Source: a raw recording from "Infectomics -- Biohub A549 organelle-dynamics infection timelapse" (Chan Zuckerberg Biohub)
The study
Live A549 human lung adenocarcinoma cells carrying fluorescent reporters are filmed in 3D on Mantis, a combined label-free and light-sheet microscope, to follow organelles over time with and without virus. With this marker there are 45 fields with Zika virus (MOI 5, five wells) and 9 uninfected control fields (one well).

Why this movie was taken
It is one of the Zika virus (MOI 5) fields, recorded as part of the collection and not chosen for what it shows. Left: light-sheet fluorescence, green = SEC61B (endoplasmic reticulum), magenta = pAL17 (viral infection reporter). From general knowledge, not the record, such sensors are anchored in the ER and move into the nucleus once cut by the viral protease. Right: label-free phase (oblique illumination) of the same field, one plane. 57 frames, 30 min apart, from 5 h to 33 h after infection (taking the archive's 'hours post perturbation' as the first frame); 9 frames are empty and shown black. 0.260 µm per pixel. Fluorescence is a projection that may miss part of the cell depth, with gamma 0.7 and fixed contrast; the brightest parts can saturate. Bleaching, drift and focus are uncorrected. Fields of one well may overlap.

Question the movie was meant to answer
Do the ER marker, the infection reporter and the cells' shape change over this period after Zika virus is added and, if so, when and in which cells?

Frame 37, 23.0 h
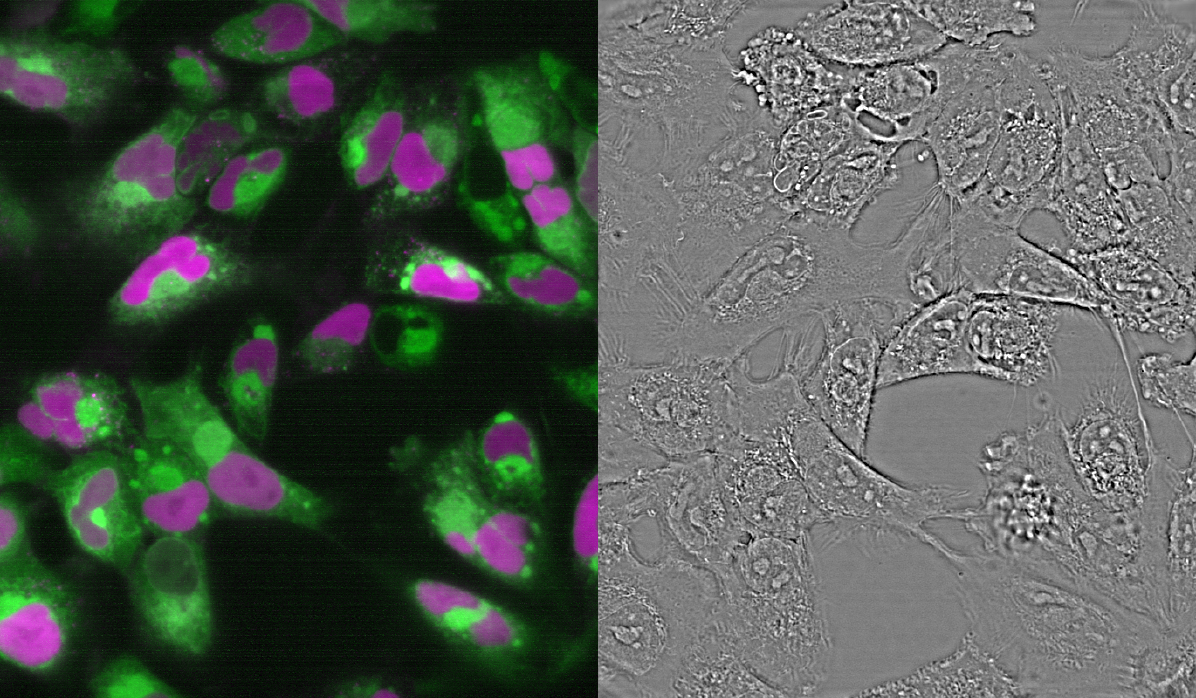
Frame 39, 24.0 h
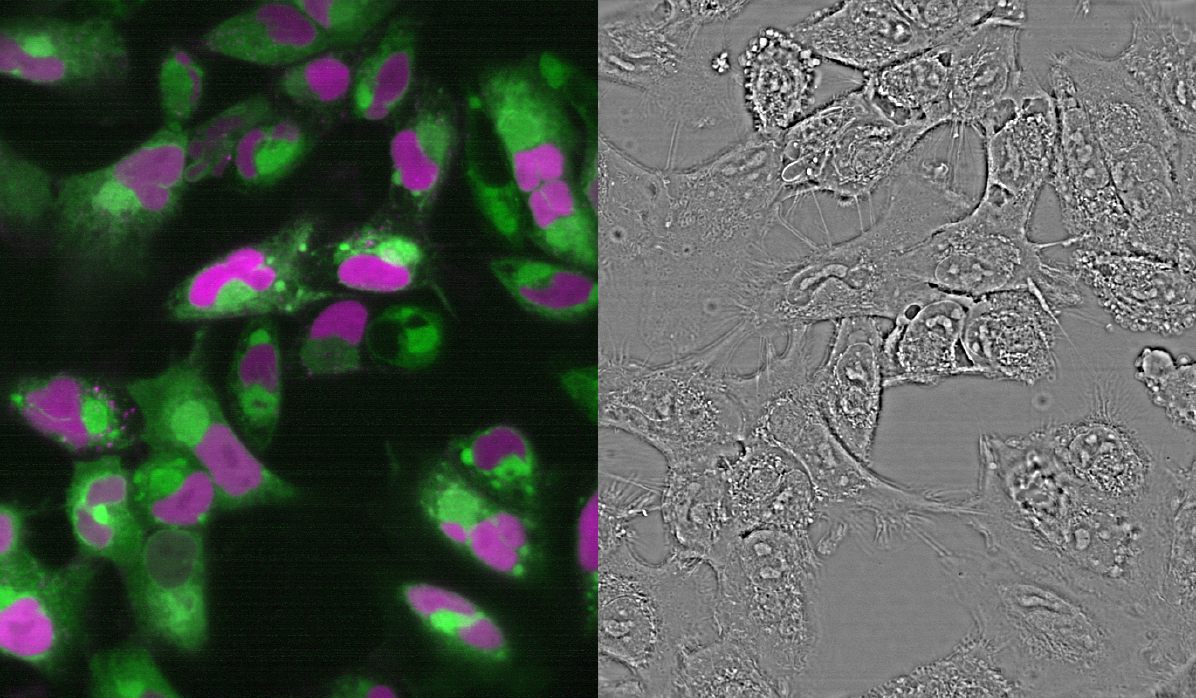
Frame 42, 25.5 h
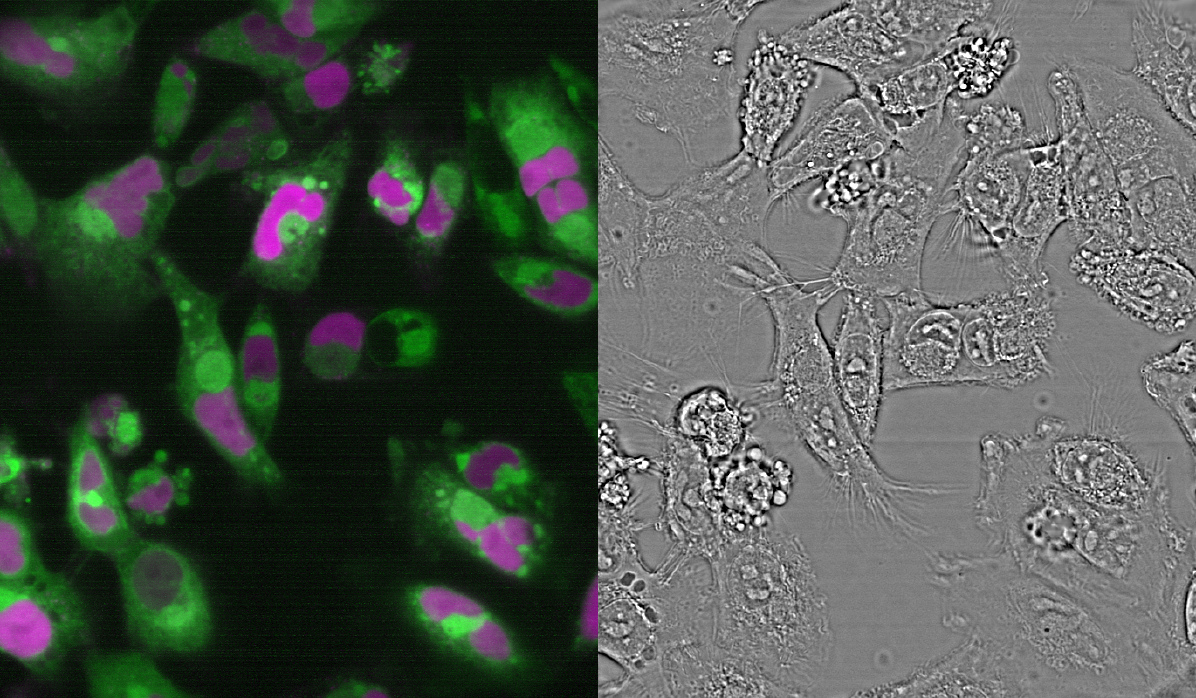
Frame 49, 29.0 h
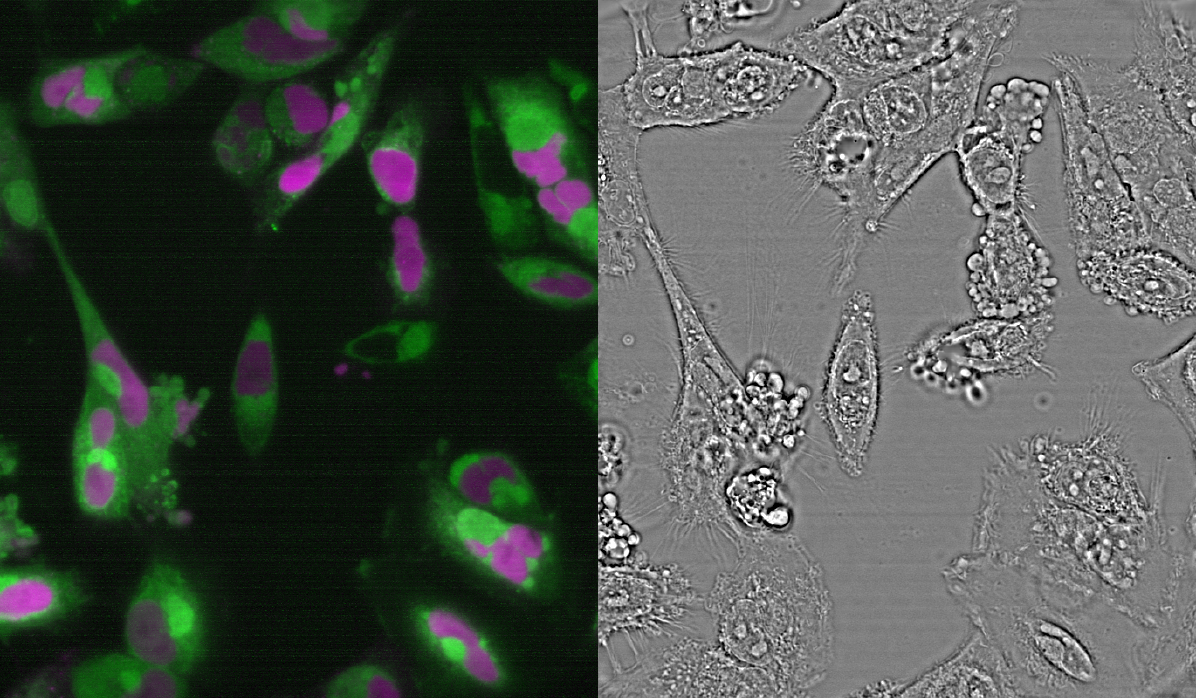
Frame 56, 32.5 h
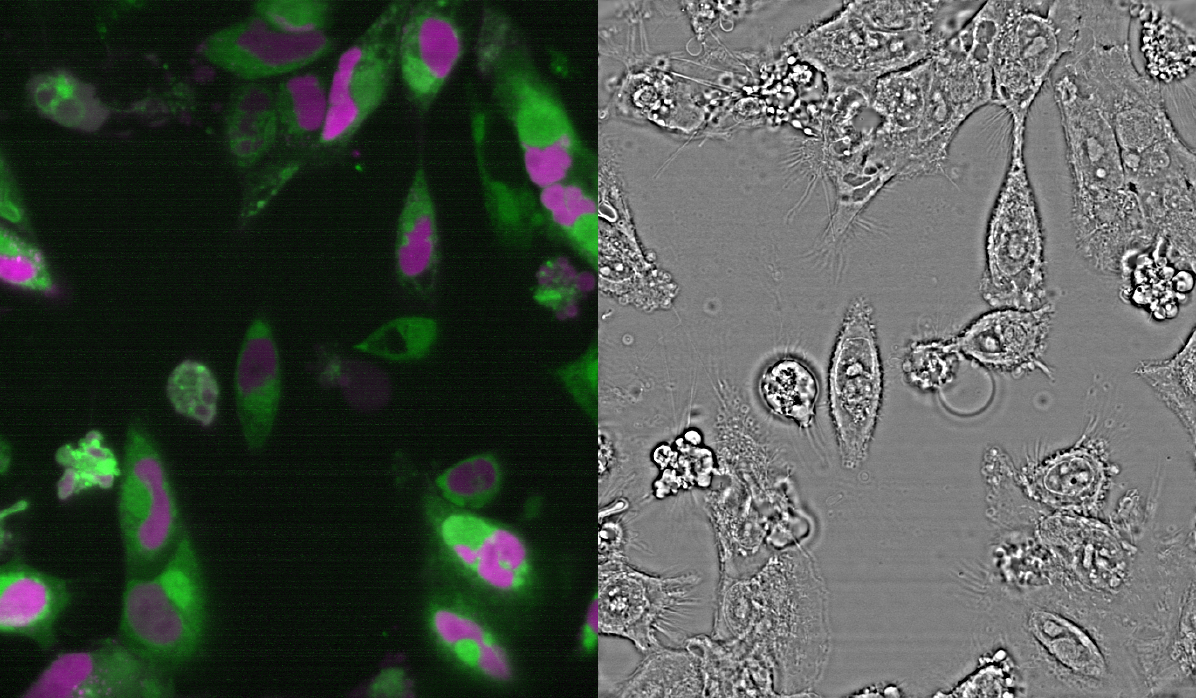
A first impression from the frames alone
The spindle cell's nucleus shortens beside an SEC61B-poor band, then re-expands as its neighbour collapses. Seen: at 25.5 h this cell has an elongated nucleus and a ring-like ER mass. From 26.5 to 28.0 h the nucleus is much shorter, and a dark, SEC61B-poor band separates it from the cytoplasm below. In phase the neighbour abuts the cell at about that level. By 29.0 h the neighbour has collapsed, the band is gone and the nucleus is long again. Inference: the neighbour squeezed or lay across the cell, reversibly displacing ER and nucleus. The ring mass disappears in this same window, so mechanical dispersal is an alternative to the notes' idea that the cell makes less of both proteins.

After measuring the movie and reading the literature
Overlapping neighbour hides part of a nucleus
In one cell of a Zika field the nucleus appears to lose more than half its area for about two hours, but the missing part lies where a neighbour's thin sheet crosses the cell and returns as that sheet withdraws, so it may have been lifted out of, or flattened within, the imaged depth instead of having shrunk.

What cannot be tested comes first: there is no z-stack, so nuclear volume, thickness and the order of the two cells in depth are unknown. This is one event in one cell; the detector that finds it found no second case in five other movies, and the uninfected field was not informative because few nuclei carry reporter.

The sighting is real. From 26.0 to 28.0 h the visible nucleus falls from 1856 to 753 px and from 61 to 32 px long; at 29.0 h it is 1977 px and 64 px. A band dark in both channels separates it from the ER below.

The biology seen is an overlap. The neighbour spreads a flat sheet across the spindle cell. In 4 of 4 frames with a dark gap, the gap lies inside the sheet's phase edges. It opens on the neighbour's side and closes from the far side. Within it, fluorescence matches the bare sheet beside the cell, which has little SEC61B because the neighbour's ER is gathered into a compact mass. When the neighbour collapses the nucleus is whole again.

Whether the nucleus was lifted or pinched is inferred. The visible lobe did not gain reporter concentration, and one dividing cell shows that totals in this display do not measure content: its integrated green halved on rounding and returned in its daughters at steady mean. The record warns of limited depth. I therefore favour a sheet passing beneath, raising or flattening the nucleus out of the displayed depth, at about 60%. The reversible dimming of the ER mass below the gap agrees.

Several measurements weaken this. The top lobe has a closed round outline in phase at 27.5-28.0 h, and two lobes show at 28.5 h, so a true constriction remains possible at about 30%. A nucleolus-like spot persists in the gap, but at 26.5-28.0 h its contrast is no higher than ordinary nuclear texture, though above bare sheet. A projection through the full depth would still have shown a raised nucleus, so the reading depends on the depth limit.

Loss of the ring-like ER mass cannot be assigned. It begins to fade at 25.5-26.0 h, before the gap but with the neighbour already abutting, is gone by 27.0 h and does not return, while green declines throughout.

The nearest paper opened, PMC8699624, reports ring-like ER bodies and bean-shaped nuclei in Zika infection, without a neighbour. The projection could have produced the apparent shortening; the overlap itself is visible independently in phase.

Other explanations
1. The lamella really pinches the nucleus into lobes, with a bridge too thin or dim to see, and it springs back (about 30%). For: closed top-lobe outline at 46-47 and two lobes at 48. Against: visible lobe not concentrated, though leak, thickness change or sectioning could mask this. Lifting and pinching may coexist.
2. Optical shadow or aberration from the lamella (about 5%). For: both channels fall together. Against: adjacent parts stay bright and the visible lobe has a rounded edge also seen in phase.
3. Active shortening, tilt or volume loss without the neighbour (about 5%). Against: gap follows the lamella in 4 of 4 frames and recovers within 0.5-1 h.
4. Separate claim, ring dispersed by pressure: cannot tell. Contrast begins to fade at 42-43, before the dark gap, but the neighbour already abuts; ring gone at 45 and does not reform. Upper-mass green falls from 34.7 to 17.6 over frames 40-57, so general loss or bleaching is a sufficient alternative.

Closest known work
Nearest opened: PMC8699624 (passages): Zika gathers ER into a toroidal body and the nucleus beside it becomes bean-shaped. Same: ring-like ER mass by a nucleus. Differs: deformation is by the cell's own ER body, with no neighbour and no transient gap.
PMC10754076 (passages): ER clusters converge near the nucleus in flavivirus infection. Differs: no mechanical dispersal in the passages read.
PMC2927909 (passages): contact inhibition, reduced in malignant cells. Same: cell encounters and overlap. Differs: no hidden or deformed nucleus in the passages read.
PMC8177636 and PMC5107983 (abstracts only): nuclei deformed by constrictions or micropillars. Differ: engineered obstacles.
Left as new: only a single unreplicated example of a neighbour's lamella transiently hiding or indenting a nucleus; the elements are ordinary.

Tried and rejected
First nuclear-dip detector missed the known event; its negatives were not used. First ring metric and first nucleolus window locked onto cell edges; replaced in a check. Reporter totals were rejected as a test of volume after the mitosis control. The nucleolus as proof of nuclear continuity was downgraded after its null test.

